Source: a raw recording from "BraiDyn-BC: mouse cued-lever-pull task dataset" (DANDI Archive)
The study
25 mice were imaged over 15 training sessions as they learned to pull a lever with the right forelimb within 1 s of a tone and hold it for water. The collection was made to relate cortex-wide activity to movement and to behavioural change during learning.

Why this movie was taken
It is one excerpt of many, not chosen for its content. Head-fixed awake male VGluT1-Cre::Ai162 mouse VG1-GC#48, training day 5; GCaMP6s in excitatory neurons reports population calcium, not single cells. Dorsal cortex through intact skull: olfactory bulbs top, visual cortex bottom, left hemisphere left. Left panel: blue-excited fluorescence, fixed contrast. Right: blue minus violet dF/F against each pixel's 25th percentile in this clip, -4.1% (black) to +23.2% (white); some blood-flow signal remains on vessels. 0 to 59.4 s, 199 frames about 0.3 s apart, each averaging 9 raw frames, so faster changes are blurred. Scale not recorded. Tones (0.2 s): successful pull 3.9, 29.4, 56.8 s; too short a pull 11.2, 15.9, 35.3, 39.4 s; missed 20.8, 25.2, 44.7, 52.2 s. Water: 4.5, 30.0, 57.4 s. Pulls and licks also occurred outside trials, e.g. pull at 47.8-48.3 s.

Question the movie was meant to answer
Does cortical activity change around tones, pulls, licks and water, where and when, and does it differ between trial outcomes or occur without them?

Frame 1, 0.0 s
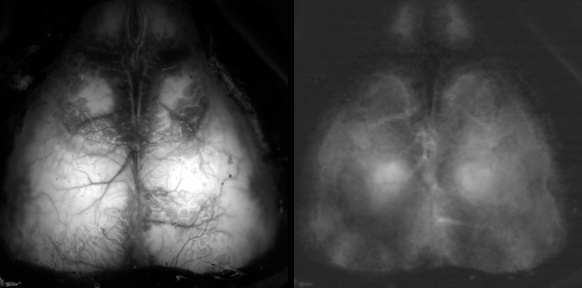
The system is the dorsal cortex of an awake mouse learning to turn a tone into a right-forelimb pull. Excitatory neurons carry GCaMP6s, which brightens when spiking and synaptic input let calcium in, so each spot pools many cell bodies and neuropil. Sensory, motor and association areas are linked within and across hemispheres. Forelimb movement is driven largely by the opposite, left motor cortex, while feedback from limb, tongue and body reaches somatosensory cortex; arousal can raise activity widely. GCaMP6s decays over hundreds of milliseconds, so quick tone, pull and lick responses may merge. The test is whether activity follows the cue, the action or the reward, and whether it also arises without them.

Nearly 4 s before the first listed tone, the cortex is already active, and the mouse is acting: its tongue touches the spout at 0.1 s, uncued. Two roughly mirror-image patches lie on either side of the midline in central cortex, the left one slightly stronger, above a modest, widespread elevation; the olfactory bulbs are also mildly raised. The patches' position suggests medial somatosensory cortex, probably hindlimb or trunk, so the body movement that goes with licking could drive them. Thin branching signals along the midline follow vessels and probably reflect residual blood-flow signal rather than neuronal calcium.

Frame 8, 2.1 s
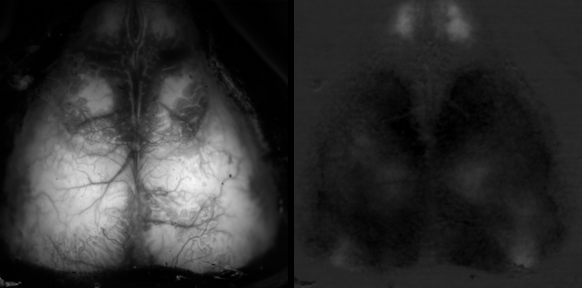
The cortex runs through a burst and then goes quiet, all before any tone. From the medial, probably hindlimb or trunk, patches, activity strengthens and broadens by 0.3-0.6 s over both hemispheres into lateral somatosensory and frontolateral cortex, while posterior medial cortex stays weaker. The mouse licked at 0.1 s and briefly pulled the lever at 0.3 s without a cue, so this bilateral pattern probably reflects motor commands, sensory feedback and arousal around a self-initiated action. Activity falls mostly between 1.2 and 2.1 s, with the right medial patch outlasting the left. The baseline is each area's lower-quartile level in this minute, not a resting zero, so indicator decay alone can carry the signal below it; reduced excitation or an imperfectly corrected blood-flow response is possible but not required.

The olfactory bulbs follow a different course: they climb as cortex starts to fade and remain active at 2.1 s, possibly through sniffing. Small posterolateral spots, near visual cortex, also stand out late. The midline vessel flash at 0.3 s comes with the lick and pull, and is probably vascular or motion-related.

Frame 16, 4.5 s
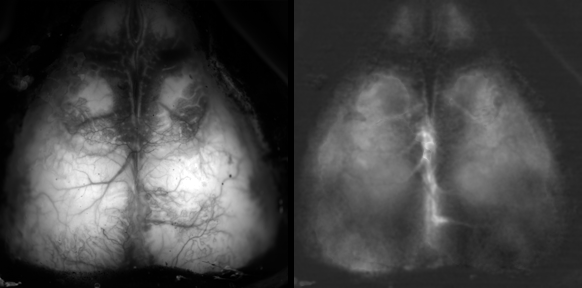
The cortex goes through two separate episodes, one spontaneous and one task-linked. At 2.4 s, before any tone and with the body nearly still, the right posterior spot grows into an intense discharge across much of right visual cortex, about 20% above baseline, with a smaller left counterpart. By 2.7 s it has halved and spread into a retrosplenial band that forks forward along the midline into paired medial frontal patches; by 3.3 s all of it is gone. With no listed stimulus or action, this looks like a synchronous burst that starts in visual networks and recruits connected midline areas, though a visual input cannot be excluded. In other mice, ongoing activity is least bilateral in monocular visual cortex (PMC6510533), which fits the lopsided start. Cortex then stays quiet through the 3.9 s tone itself.

Frontal, central and lateral cortex rise on both sides by 4.2 s, as the pull and licking that began at 4.1 s get under way, and strengthen by 4.5 s, while posterior medial and right visual cortex stay weaker. Because the rise begins before water, reward cannot start it; cue, pull, licking and arousal overlap. Activity is not confined to left motor cortex, so feedback and body movement probably contribute. The olfactory bulbs also rise again, perhaps with sniffing. The midline vessels flare as they did at 0.3 s, probably from blood flow or brain motion accompanying movement.

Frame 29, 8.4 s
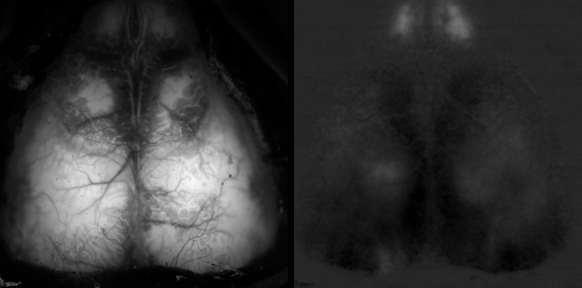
The cortex extends its response well into the reward period, then shuts down from front to back. The mouse keeps the lever pulled until 6.5 s and licks until 5.8 s, so the long response has long behaviour to match. After water at 4.5 s, frontal, central and lateral areas strengthen on both sides by 5.1 s, and central somatosensory cortex stays high through 6.6 s, probably fed by limb holding, licking, swallowing and body movement. The left hemisphere's strong central focus, near forelimb cortex, fits use of the right limb, but the equally strong right medial patch argues for whole-body involvement.

Frontal cortex fades first, by 7.2 s. A second pull at 7.1-7.5 s, without licking, brings no new frontal rise and only slows the somatosensory decline. At 7.5 s visual cortex on both sides jumps to about 11%, then fades with the rest, and by 8.4 s most cortex is at or below baseline, with only a weak left medial remnant. The olfactory bulbs climb, stay high through 7.8 s and outlast the cortex, as after the spontaneous burst, so this sequence is not unique to reward. The midline vessel signal drops once licking stops, at 6.0 s, while the lever is still held and cortex remains active.

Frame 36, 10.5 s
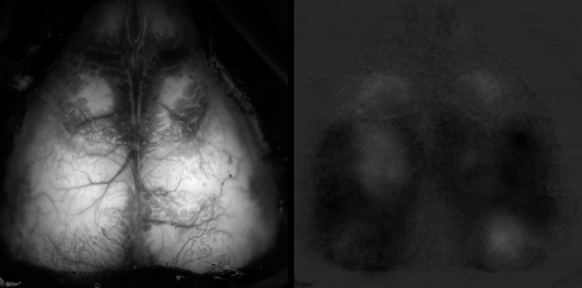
The cortex settles into a low, patchy resting state, with local groups of excitatory neurons firing while most areas stay below baseline. By 9.0 s posterior cortex on both sides is deeply depressed, including visual areas, and the olfactory bulbs lose their long response by 9.6 s, so whatever drove them, perhaps sniffing, has ended.

Right visual cortex then rebounds by 9.6 s and stays active through 10.5 s, with only a faint left counterpart at 10.2 s. This repeats the site of the 2.4 s discharge, but more weakly and for longer, which favours recurring local network activity in a quiet cortex; one-sided visual input remains possible. Lateral sensory areas on both sides are briefly active around 9.6 s, and paired frontal, probably secondary motor, patches peak near 9.9 s.

At 10.5 s left central sensorimotor cortex rises almost alone, 0.7 s before the next tone. Right-limb movement or feedback could explain it, but the cue cannot.

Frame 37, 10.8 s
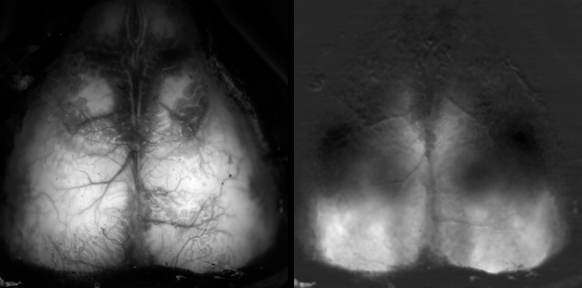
Posterior cortex fires in a large, bilateral burst within about 0.3 s, ahead of the 11.2 s tone and with no pull or lick recorded. Visual cortex on both sides goes from mostly below baseline, apart from the right visual focus, to about 14-17% above it. A weaker band follows the midline forward through retrosplenial cortex into medial sensorimotor and probably cingulate areas. Lateral somatosensory cortex stays depressed, so this is not the movement-like pattern seen at 0.6 or 5.1 s. The vessels stay darker than the tissue between them, which favours neuronal calcium over blood flow.

Visual and retrosplenial areas are densely interconnected, and callosal or shared thalamic input could synchronise the hemispheres. In other mice, activity without stimulus or movement fluctuates together in both hemispheres, most strongly near the midline (PMC6510533). An unlisted visual input or an arousal shift could also trigger it.

The frontal patches have faded, but left central sensorimotor cortex keeps its small lead of 1-3% over the right. It could be early right-limb engagement, though it is too weak to call a build-up.

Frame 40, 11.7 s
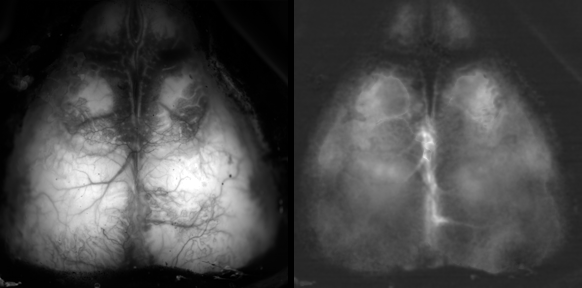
The cortex switches from its posterior burst to the frontal and sensorimotor pattern around the 11.2 s tone. Visual activity is already falling at 11.1 s while paired frontal areas begin to rise, but 0.3 s averaging leaves it uncertain whether that rise precedes the cue. By 11.4 s frontal cortex leads on both sides and parts of visual cortex have sunk below baseline. Part of the posterior fall is indicator decay; movement or arousal may also have ended the burst.

By 11.7 s frontal motor areas strengthen and central sensorimotor cortex joins, more on the left than the right, with lateral areas and olfactory bulbs. The left bias fits right-limb command and feedback. This resembles the first trial's start, yet the pull here was too short and no water came, so reward is not needed to recruit this network.

The midline vessels flare again, having stayed dark during the strong posterior burst, so their signal probably follows movement or blood flow rather than cortical activity in general.

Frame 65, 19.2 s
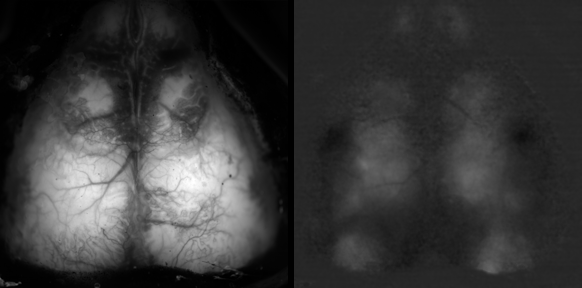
The cortex runs two unrewarded pull responses through a similar course, so the network does not depend on water. The first pull lasts from 11.5 to 12.4 s, with licking; by 12.9 s frontal activity has faded while the medial, probably hindlimb or trunk, patches remain strong, the right more so, and by 14.1 s only weak remnants persist. After the 15.9 s tone the mouse pulls at 16.4-17.2 s and licks a dry spout at 16.5-17.0 s. Frontal, central and lateral areas climb from 16.5 s, peak at 17.1 s, and much of somatosensory cortex remains active at 18.0 s. These responses stay above half their peak for about 1.2 and 1.8 s, shorter than the 3.3 s after the long rewarded pull, which fits the length of the action.

Visual cortex varies independently of outcome. It is depressed on both sides near 13.5-14 s, then climbs without a cue to about 10% by 15.9 s, alongside retrosplenial cortex and a mild cortex-wide rise; it is strong at 16.8 s. Pre-tone network state or arousal probably adds to the second response.

The olfactory bulbs again peak late, at 12.9 and 17.7 s, after the vessel flares have ended. By 19.2 s weak medial and visual patches remain, while paired lateral spots fall below baseline.

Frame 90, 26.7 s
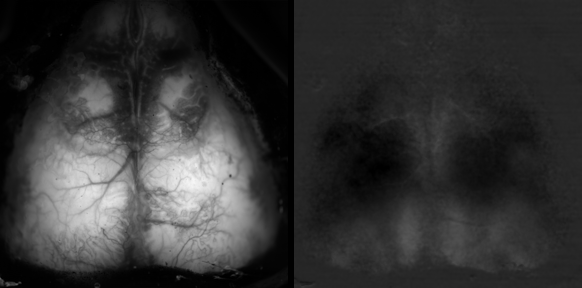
The cortex shows no pull network after either missed tone, then recruits a similar one around an uncued lick. At 21.3 s, about 0.5 s after the first miss, visual cortex on both sides and the retrosplenial band jump from a few per cent to about 8-13%, and visual cortex peaks near 15% at 21.6 s while parts of frontolateral cortex are below baseline. A weak right visual focus was already there at 20.4 s, so posterior networks were primed, but the burst itself followed the tone, which cannot be ruled out as its trigger; an inattentive or internally driven state is as likely. Visual activity persists at 22.8 s.

Paired frontal patches then rise first, by 23.4 s, before central and lateral cortex join at 24.0-24.3 s. The only recorded act is a single lick at 23.9 s, with no pull and little body movement, so the frontal phase may prepare the tongue movement. The midline vessels flare with this lick alone. The olfactory bulbs are already up at 22.8 s, so they do not always trail the cortex.

This response is still fading at the second missed tone, 25.2 s, and no area of sensorimotor cortex rises after it. By 26.7 s central sensorimotor cortex is below baseline while posterior medial, probably retrosplenial and visual, areas are modestly active.

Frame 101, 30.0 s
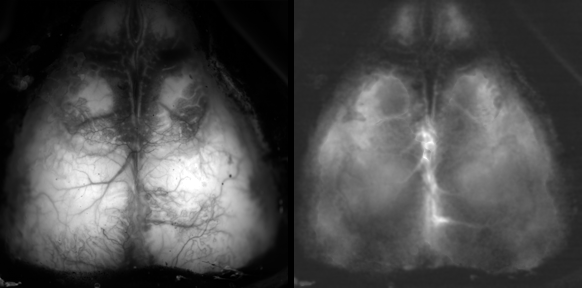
The cortex prepares, or begins acting, before the cue: frontolateral areas on both sides start to rise by 28.2 s and are strong by 28.8 s, 0.6 s ahead of the 29.4 s tone, then ease slightly by the time it sounds. They probably include anterolateral motor cortex, which in other mice is needed for planning directional licks (PMC10620095). No lick or pull is recorded here and body movement is low, so anticipation or preparation is the likelier reading, although small jaw, tongue or whisker movements would escape the sensors. The tone cannot drive it.

This follows a quiet phase in which a retrosplenial band peaks at 27.0 s beside depressed sensorimotor cortex, then right posterolateral visual cortex peaks near 28.2 s. By 29.4 s visual cortex is below baseline, while frontal activity extends laterally.

The pull starts at 29.6 s and licking at 29.7 s, and activity spreads at once into central and lateral somatosensory cortex and the olfactory bulbs, probably adding limb, mouth and body feedback. Water arrives only at 30.0 s and explains little of this. The midline vessels flare only with this movement, not during the earlier frontal activity, again favouring movement or blood flow. Success here followed frontal engagement, but one trial cannot show that it helped.

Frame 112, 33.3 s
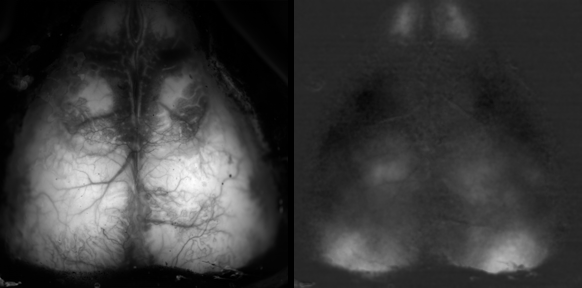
The cortex carries its response into the reward period, then hands activity from front to back, as after the first success. At 30.6 s, just after water, frontolateral and lateral areas peak on both sides while the mouse licks (to 31.2 s) and holds the lever (to 31.6 s). By 31.2 s the paired medial, probably hindlimb or trunk, patches dominate. Left central sensorimotor cortex stays broadly active and is still strong at 32.1 s, outweighing the right, half a second after the lever is released. This fits right-forelimb use and its feedback, though posture could contribute.

Small posterolateral foci, present by 31.2 s, grow abruptly at 32.1 s and peak at 32.4 s, at about 12% in left and 16% in right visual cortex, while somatosensory cortex is still high. Everything then falls together, visual cortex more slowly, so that by 33.3 s it holds about half its peak while frontolateral cortex is below baseline and a small left central remnant persists. The cortex thus changes state rather than simply falling silent. Disengagement from the action may release visual networks, but similar bursts arose without reward.

The olfactory bulbs stay high through 32.7 s and outlast frontal activity, while the vessel flare has ended by 31.8 s, soon after licking stops.

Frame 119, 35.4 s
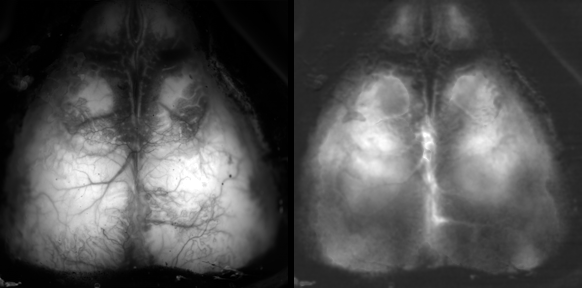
The cortex re-enters its movement-like state before the cue, so the 35.3 s tone cannot have started it. Visual activity first drains away between 33.6 and 34.5 s while lateral sensorimotor areas sit below baseline. A faint retrosplenial band and paired frontal, probably secondary motor, patches are left, the frontal pair appearing first on the right. By 34.8 s frontal, central and lateral cortex are rising on both sides, while visual cortex stays near its floor.

The mouse touches the spout at 34.9 s, and the midline vessels flare with it, unlike during the frontal rise before the second success, so the mouse was already licking rather than only preparing. Activity keeps climbing through 35.4 s, strongest in left central sensorimotor cortex at about 20%, although no lever movement has yet been recorded. This could be right-limb command or paw movement too small for the lever, and the tone may add to it. Visual cortex and the olfactory bulbs also recover by then. The mouse was acting when the tone came, but whether that explains its too-short pull is a guess.

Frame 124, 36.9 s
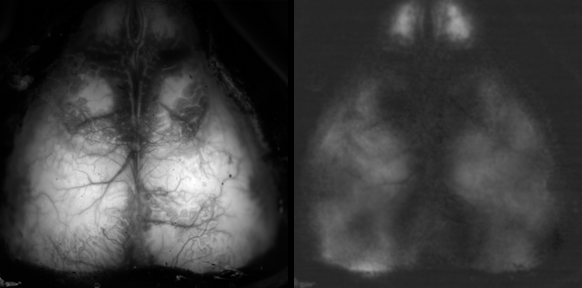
The cortex completes its response to the too-short pull without water. Central sensorimotor activity peaks at 35.7-36.0 s, as the single brief lever movement comes at 35.9 s, in two adjacent left foci, probably forelimb and hindlimb or trunk cortex, while the right side catches up. The left lead suits right-limb command and feedback; the later, more even pattern suggests whole-body movement. Most of the rise came before the lever moved, so feedback from it cannot have started the response. The decline from 36.3 s is steep, leaving medial frontal cortex near baseline by 36.9 s and only weak central and lateral remnants. Because indicator decay contributes, firing probably dropped earlier.

The response stays above half its peak for about 1.8 s, the same as after the unrewarded 15.9 s tone and less than the 3.3 and 2.7 s of the two rewarded trials, whose pulls and licking lasted 2 s or so. The length of the action may set the duration, so outcome alone need not.

The midline vessel signal falls by more than half between 35.7 and 36.0 s while cortex stays near peak. Such abruptness favours movement over slow blood-flow change. The olfactory bulbs keep climbing to 36.6 s, perhaps with sniffing, and left visual cortex stays active.

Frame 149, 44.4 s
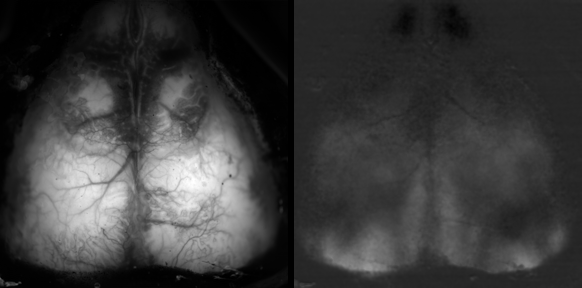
The cortex alternates between two states here: a retrosplenial-visual one when the mouse is not pulling or licking, and the pull network after a cue. As the last response dies away, visual cortex on both sides bursts to about 13% at 37.8 s, with a band along the midline into retrosplenial cortex; no tone, pull or lick accompanies it. By 38.1 s it has mostly collapsed and central sensorimotor cortex lies below baseline on both sides. At 39.3 s, just before the tone, a retrosplenial band and left visual cortex are active, but right visual cortex is deeply depressed, so even paired visual areas can diverge.

Frontal, central and lateral cortex begin to rise at 39.6 s, as the pull and licking start at 39.7 s, and peak on both sides at 40.2-40.5 s with the olfactory bulbs climbing, again without water. Because sensorimotor cortex was low at 39.3 s, cue or action recruited it. A second brief pull at 40.7 s, without licking, adds no new peak. A too-short pull can therefore follow a quiet state, weakening the idea that acting early explains such failures.

Most of this is gone by 42.0 s. The retrosplenial band returns by 42.9 s and visual cortex on both sides by 44.4 s, stronger on the left, before the next tone, while the bulbs fall below baseline, perhaps as sniffing slows.

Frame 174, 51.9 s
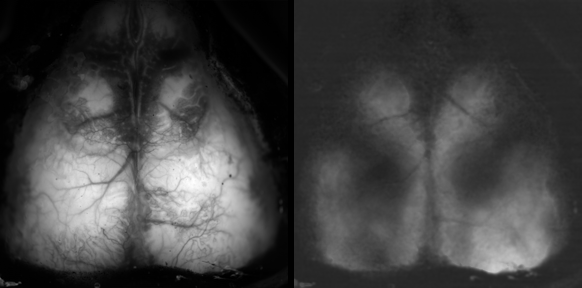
The cortex launches its pull network with no tone and no water. At the missed 44.7 s tone, retrosplenial cortex and, slightly, lateral cortex step up for about half a second, but central areas do not, and by 45.6 s most cortex is near or below baseline. Visual cortex then bursts on both sides, from 46.8 s to about 20% at 47.1 s, while central sensorimotor cortex is low and the body still; by 47.4 s it has spread into a retrosplenial band that forks forward into medial frontal cortex. An uncued pull with licking follows at 47.8 s. By 48.0 s frontal and lateral cortex are raised bilaterally, peaking at 48.6 s, so self-initiated action, with its limb and mouth feedback and arousal, is enough to recruit them. The midline vessels flare strongly with it, the clearest support yet that their signal accompanies movement.

By 49.5 s weaker frontolateral activity and the olfactory bulbs remain, while left visual cortex is deeply depressed. Paired frontal patches stand almost alone at 50.7 s. At 51.6 s right visual cortex bursts to about 20%, the left to half that, and by 51.9 s, just before the next tone, a midline band joins visual and frontal areas, with central sensorimotor cortex low and vessels dark. This resembles 10.8 s. That state preceded a short pull and this one a miss, so it probably does not fix the outcome.

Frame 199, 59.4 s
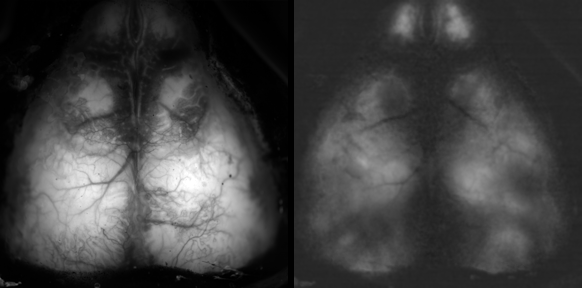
The cortex falls silent through a missed tone, bursts once more in visual areas, then launches the pull network. The visual and retrosplenial burst has already collapsed by 52.5 s, 0.3 s after the 52.2 s tone, and by 53.1 s central and posterior cortex lie below baseline; because that baseline is only the lower quartile of this minute, decay into a quiet state is enough to explain it. No sensorimotor rise follows the tone. After a mild left-biased visual and retrosplenial rise near 55 s, most areas are near baseline at 55.8 s, with a right visual focus depressed.

That same right visual cortex then fires to about 20% at 56.4 s, the left to about 9%, just before the 56.8 s tone, and fades within 0.6 s. At 57.0 s frontal and central cortex are still quiet, so this success needed no visible frontal build-up, unlike the one at 29.4 s. Pull and licking start at 57.1-57.3 s, and by 57.3 s frontal, central and lateral areas are already rising before water at 57.4 s; frontal cortex peaks at 57.9 s, medial somatosensory cortex near 58.5 s. At 59.4 s somatosensory activity persists, the bulbs remain high and the vessels are dark.

Across the clip, this network follows action, cued or not and rewarded or not, more closely than tone or outcome; three successes cannot isolate reward.

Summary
Excitatory neurons across the dorsal cortex shift between a movement-like network, a posterior network and quiet periods. The movement-like network joins frontal, central and lateral areas of both hemispheres. It appears around an uncued lick and pull at the start (0.6 s), with successful pulls (4.2-7.5, 29.7-32.4, 57.3-59.4 s) and too-short pulls (11.4-12.6, 16.5-18.0, 34.8-36.6, 39.6-41.1 s), around a lone lick (24.0 s) and during an uncued pull (48.0 s). Left central sensorimotor cortex is often stronger, as at 35.4 s, which fits right-forelimb control, but the difference is modest and absent at 40.5 s. The wide bilateral spread probably adds posture, licking, sensory feedback and arousal.

Between these episodes, visual cortex bursts abruptly, often to 13-20%, spreading along the retrosplenial midline (2.4, 10.8, 21.3, 37.8, 47.1, 51.6 s) or staying largely visual (56.4 s). After the first two rewarded responses a visual rise comes while sensorimotor cortex is still fading (7.5, 32.4 s). The olfactory bulbs lag the sensorimotor network by about 0.6 s. GCaMP6s decay, residual blood-flow signal and a baseline set at each pixel's lower quartile limit how exactly onsets and depressions can be read.

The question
The movie answers this partly. Cortical activity clearly changes around pulls and licks, rising in frontal, central and lateral areas within the same 0.3 s as the action, 0.2-0.6 s after the tone. It needs neither tone nor water (0.6, 24.0, 48.0 s), and twice rises before a tone: once with a recorded lick (34.8 s), once frontally with no recorded lick or pull (28.2-28.8 s). After all four missed tones no movement-like response appears in any frame, though the retrosplenial or visual signal stepped up after two (20.8, 44.7 s). In other mice, widespread bilateral activity likewise follows a cue only when it leads to movement (PMC8324299). Successful and too-short pulls recruit similar areas with overlapping peaks (13-16% against 11-15%). Rewarded responses last longer, 2.1-3.3 s above half peak against 1.2-1.8 s, but pulling and licking also lasted longer. Tone, pull, licking and water overlap, so three successes cannot separate them.

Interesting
1. Most abrupt visual bursts begin when sensorimotor cortex is low (2.4, 10.8, 37.8, 47.1, 56.4 s), suggesting competing action and resting states. The alternation is not strict: visual cortex joins the pull network at 16.8 s, and over the whole clip the two rise together weakly. Similar bursts occur in this mouse's tone-free resting recording, so the task is not needed. Pupil and body video, then optogenetic silencing of retrosplenial cortex, could test whether one state suppresses the other.

2. The olfactory bulbs repeatedly stay high as cortex fades (7.8, 18.0, 32.7, 36.9 s), even without reward. Sniffing or lasting arousal could explain this. The lag is fairly secure, the cause a guess; they also rose early at 22.8 s. Recording respiration and blocking nasal airflow would separate sniffing from arousal.

3. Right visual cortex often leads or outweighs the left (2.4, 51.6, 56.4 s), which could reflect a locally excitable network or one-sided visual input. The same bias appears in this mouse's day 1 rest and day 12 task clips but not in another mouse, so it may be individual. Imaging in darkness, with eye tracking and across sessions, would distinguish these.

